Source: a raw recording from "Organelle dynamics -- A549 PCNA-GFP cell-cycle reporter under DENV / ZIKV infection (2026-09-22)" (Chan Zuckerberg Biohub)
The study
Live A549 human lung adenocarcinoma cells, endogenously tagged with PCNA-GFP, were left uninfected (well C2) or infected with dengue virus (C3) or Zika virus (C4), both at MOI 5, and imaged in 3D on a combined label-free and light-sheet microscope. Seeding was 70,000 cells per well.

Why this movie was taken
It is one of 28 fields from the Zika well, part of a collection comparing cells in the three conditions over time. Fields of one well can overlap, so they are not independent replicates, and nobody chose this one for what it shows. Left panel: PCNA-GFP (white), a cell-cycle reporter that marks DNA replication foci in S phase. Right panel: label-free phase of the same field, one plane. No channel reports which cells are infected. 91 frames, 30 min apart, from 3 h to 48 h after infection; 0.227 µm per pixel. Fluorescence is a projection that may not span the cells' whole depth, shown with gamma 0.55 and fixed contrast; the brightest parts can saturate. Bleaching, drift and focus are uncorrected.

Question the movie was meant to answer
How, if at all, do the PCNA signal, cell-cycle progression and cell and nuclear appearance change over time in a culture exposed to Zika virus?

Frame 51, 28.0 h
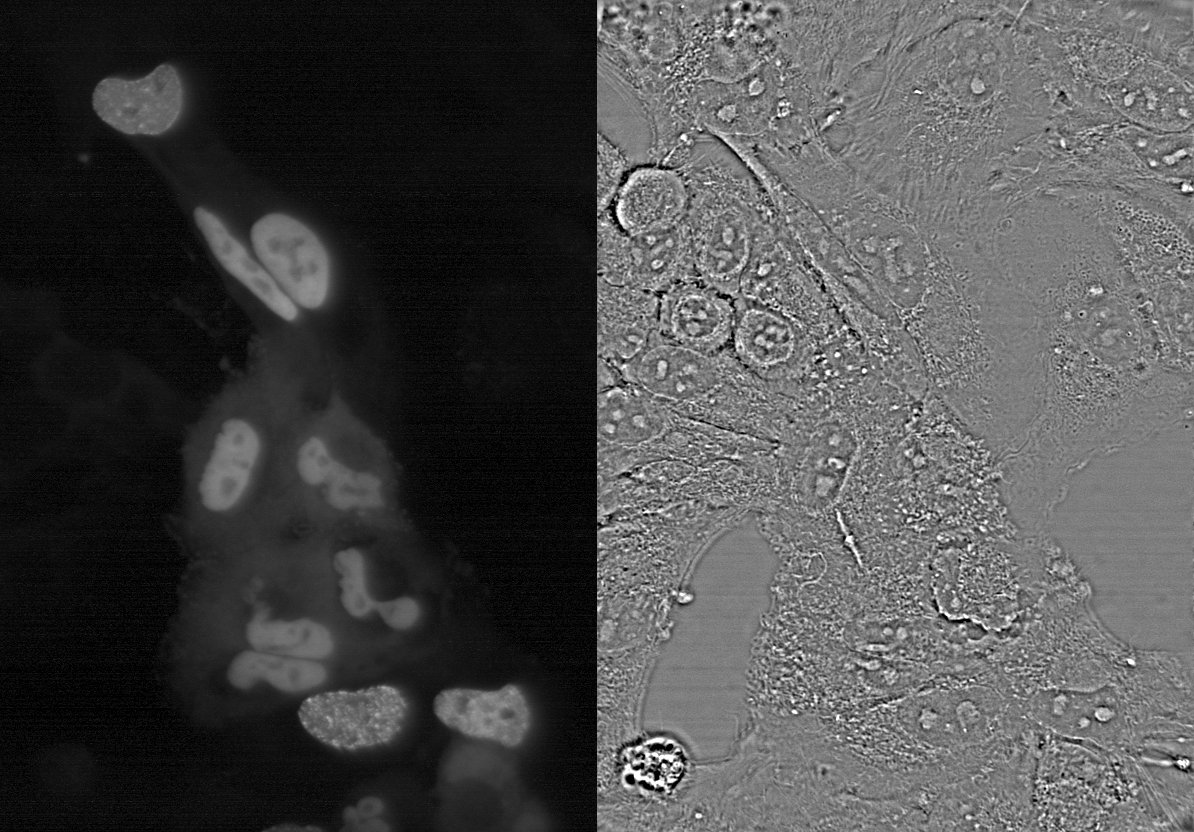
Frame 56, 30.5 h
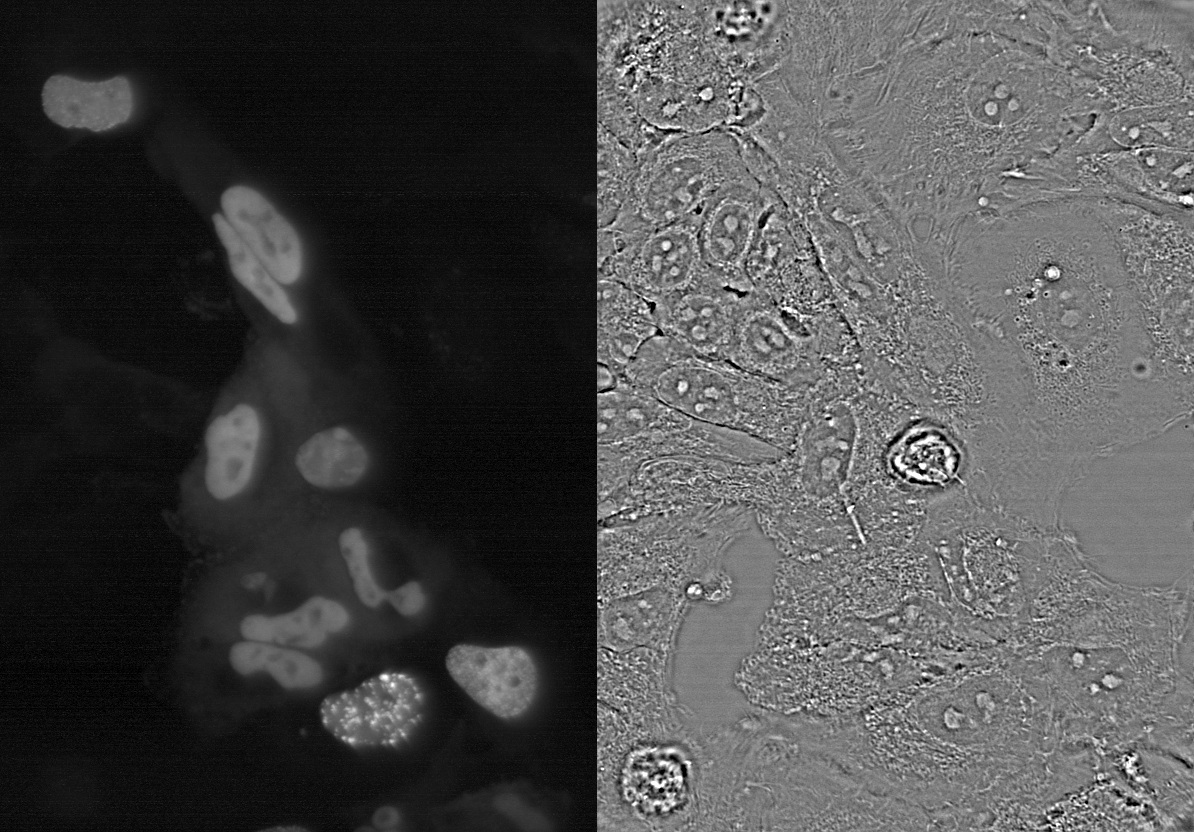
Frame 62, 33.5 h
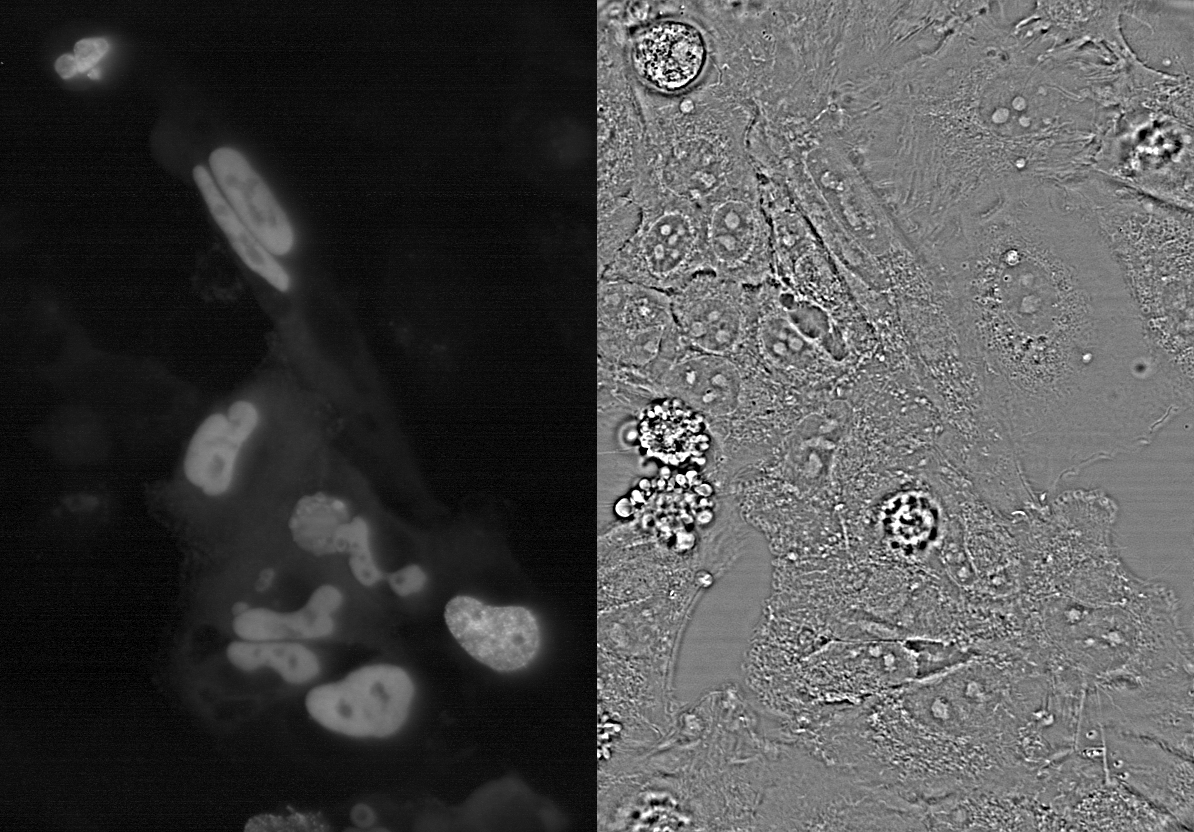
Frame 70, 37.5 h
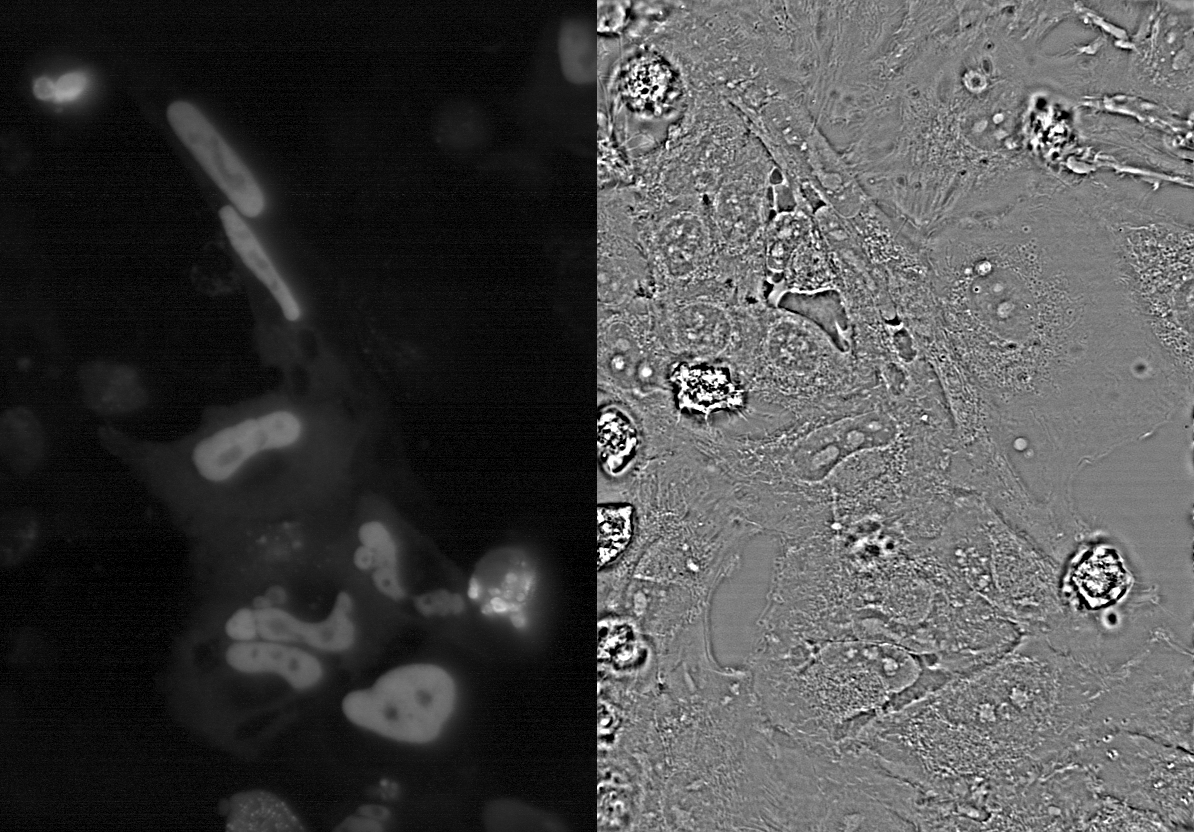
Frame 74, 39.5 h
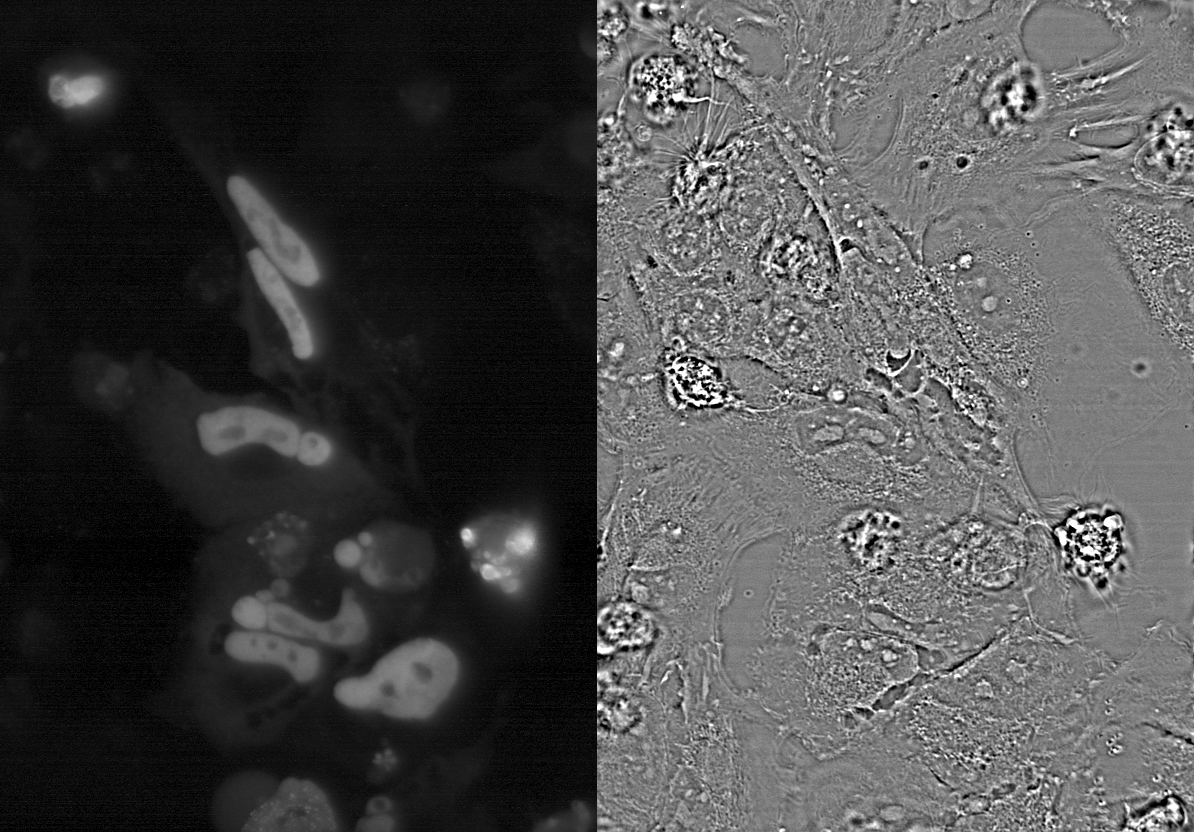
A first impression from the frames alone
Later S phases may not reach the coarse late-S PCNA pattern. Seen: four nuclei (two central neighbours at 6.5 and 10.5 h, lobed cell at 15-16 h, lower-edge cell at 30-31 h) pass through few, large, bright foci before PCNA turns smooth. The upper-edge cell instead fades from fine grain to smooth between about 26 and 30 h with no coarse stage in the sheet frames, then dies at 32.0 h. The 22.5 h entrant stays finely granular for about 13 h until it dies. The bottom-edge nucleus goes from granular to smooth by about 42 h, also without a clear coarse stage. Established: coarse foci mark late heterochromatin replication. Inference: some late cells may abandon or stall S phase and unload clamps early, so 'G2' in my notes could be incomplete replication.

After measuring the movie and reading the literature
Some cells lose replication spots before dying
In two of three Zika fields one cell clearly lost its DNA-replication spots without the usual clumped final stage and died hours later, whereas all 24 uninfected cells followed showed that stage; whether the virus causes this was not tested.

What could not be tested comes first: no EdU, DNA content, infection label or 3D stack is available, each condition is one well, and I found no uninfected cell dying in S to compare. Halted replication and a viral cause are therefore inference.

A cycling cell's PCNA normally runs from fine grain to large bright foci and then turns smooth abruptly. Of the reader's three exceptions, one of three holds. The upper-edge cell enters S at frame 26; between frames 48 and 56 its texture sinks from 0.15 to 0.07 with no coarse frame, every frame inspected, and it fragments at frame 60. A nucleus lower in the same frames becomes coarse (0.31) and switches off normally, so whole-frame focus, bleaching and display are excluded. Its integrated signal falls 26%, however, so local movement out of the projected depth is not fully excluded. The 22.5 h entrant dies still granular at 13.5 h, barely late. The bottom nucleus is border-cut and shows puncta.

In two uninfected fields 24 of 24 exits are coarse; 23 measured peaks are 0.27-0.47. In three Zika fields 11 of 13 classifiable endings are also coarse, several of them in late S entrants, so 'later S phases' is wrong. The second clear exception fades at frames 10-22 and fragments at frame 27; its total signal rises, which argues against leaving the projection. Two further Zika cells are weaker. Two of 13 against 0 of 24 gives P about 0.12. In the one dengue field three nuclei lose foci and regain them, which argues that smooth did not mean finished; but two of these are adjacent and synchronous, at least two other dengue nuclei end normally, and one fader had nearly control-level texture beforehand.

Other results against a simple story: exit speed overlaps controls (about 1 h in the second Zika case, 0.5 h in dengue #10); texture fails to flag some visibly coarse exits in one Zika field; one cell died with foci intact; one dengue nucleus may have survived about 17 h after first losing foci.

The best reading is premature loss of chromatin-bound PCNA in a minority of stressed cells, usually before death. A general pre-death shutdown is likelier than a viral block. The nearest paper opened shows hydroxyurea dissolving live PCNA foci in minutes, reversibly; Zika-linked DNA damage is reported in neural progenitors. What remains new is only the occurrence in these cultures. No paper accompanies the record. Practical caution: in these movies a smooth nucleus should not be called G2 unless its coarse stage was seen.

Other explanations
1. Coarse stage missed in time or depth: every frame inspected for the main upper cell; about 7% for it, about 40% for the border-cut bottom nucleus. other3 #0 was seen at every frame f18-28 and alternate frames before.
2. Local defocus, nuclear lifting, or leaving the projected depth: about 12%. Against: nucleolar holes and rim spots stay visible; neighbours in the same frames are sharp. For: the upper cell's integrated signal falls 26%; no 3D data; the edge-steepness test failed for this cell during the fade (merged segmentation) and is confounded by rim foci. Dengue #17/#12 lose foci at the same time in adjacent nuclei, as do #0/#2, so a local focal change is harder to exclude there.
3. General shutdown before apoptosis from any cause: about 60% as mechanism class. No uninfected S-phase death was available to compare.
4. Infection-triggered replication stress or checkpoint: about 15%; undecidable without an infection label.
5. Rare normal variation: 0 of 24 controls, but the 95% upper limit is about 12%, so a rare normal form is not excluded.
6. Chance: 2 of 13 against 0 of 24, P about 0.12; adding the two weaker cells, 4 of 15, P about 0.02 (hand calculation; cells in a well are not independent, and scoring was unblinded).

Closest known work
PMC11765805 (opened, passages), nearest: live PCNA in HeLa; hydroxyurea dissolves PCNA foci within about 5 min into the diffuse pool, and they return on washout. Same: foci vanish in S and can return. Different: drug, no virus, cells recover and cycle on; here no drug, a fade over hours in the main cell, and death follows. Left as new: only the occurrence in a few cells of flavivirus-exposed cultures, before death.
PMC9093132 (opened, passages): Zika in human neural progenitors gives DNA damage and unscheduled mitotic entry without Chk1/Chk2 activation. Different cell type and endpoint; no live PCNA in the passages read.
PMC3447815 (not opened; abstract): PCNA chromobody time-lapse separating early, mid and late S.
PMC5464964 (not opened; abstract): endogenous PCNA as a cell-cycle reporter.
PMC9937006 (not opened; abstract): coronavirus polymerase binds host DNA polymerase delta and arrests S phase.

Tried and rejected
First segmentation broke tracks of coarse nuclei; replaced. Low texture threshold picked up apoptotic bodies and large nucleoli; removed by eye. Texture alone fails as a classifier in other2 (bright cytoplasm, touching nuclei), where coarse exits were called by eye. Edge steepness was a poor focus test. Rejected: time after infection as divider; 22.5 h entrant as stalled; slowness of exit as criterion. Unresolved: dengue #18 (0.25 to 0.11 soon after entry), dengue #6 (border-cut), identity of dengue #12 after its neighbour dies about f42. Corrected on re-check: other2 #32 fade-to-death is about 5 h, not 10 h. Not done: three unopened movies, 3D, blinded scoring, uninfected S-phase deaths.

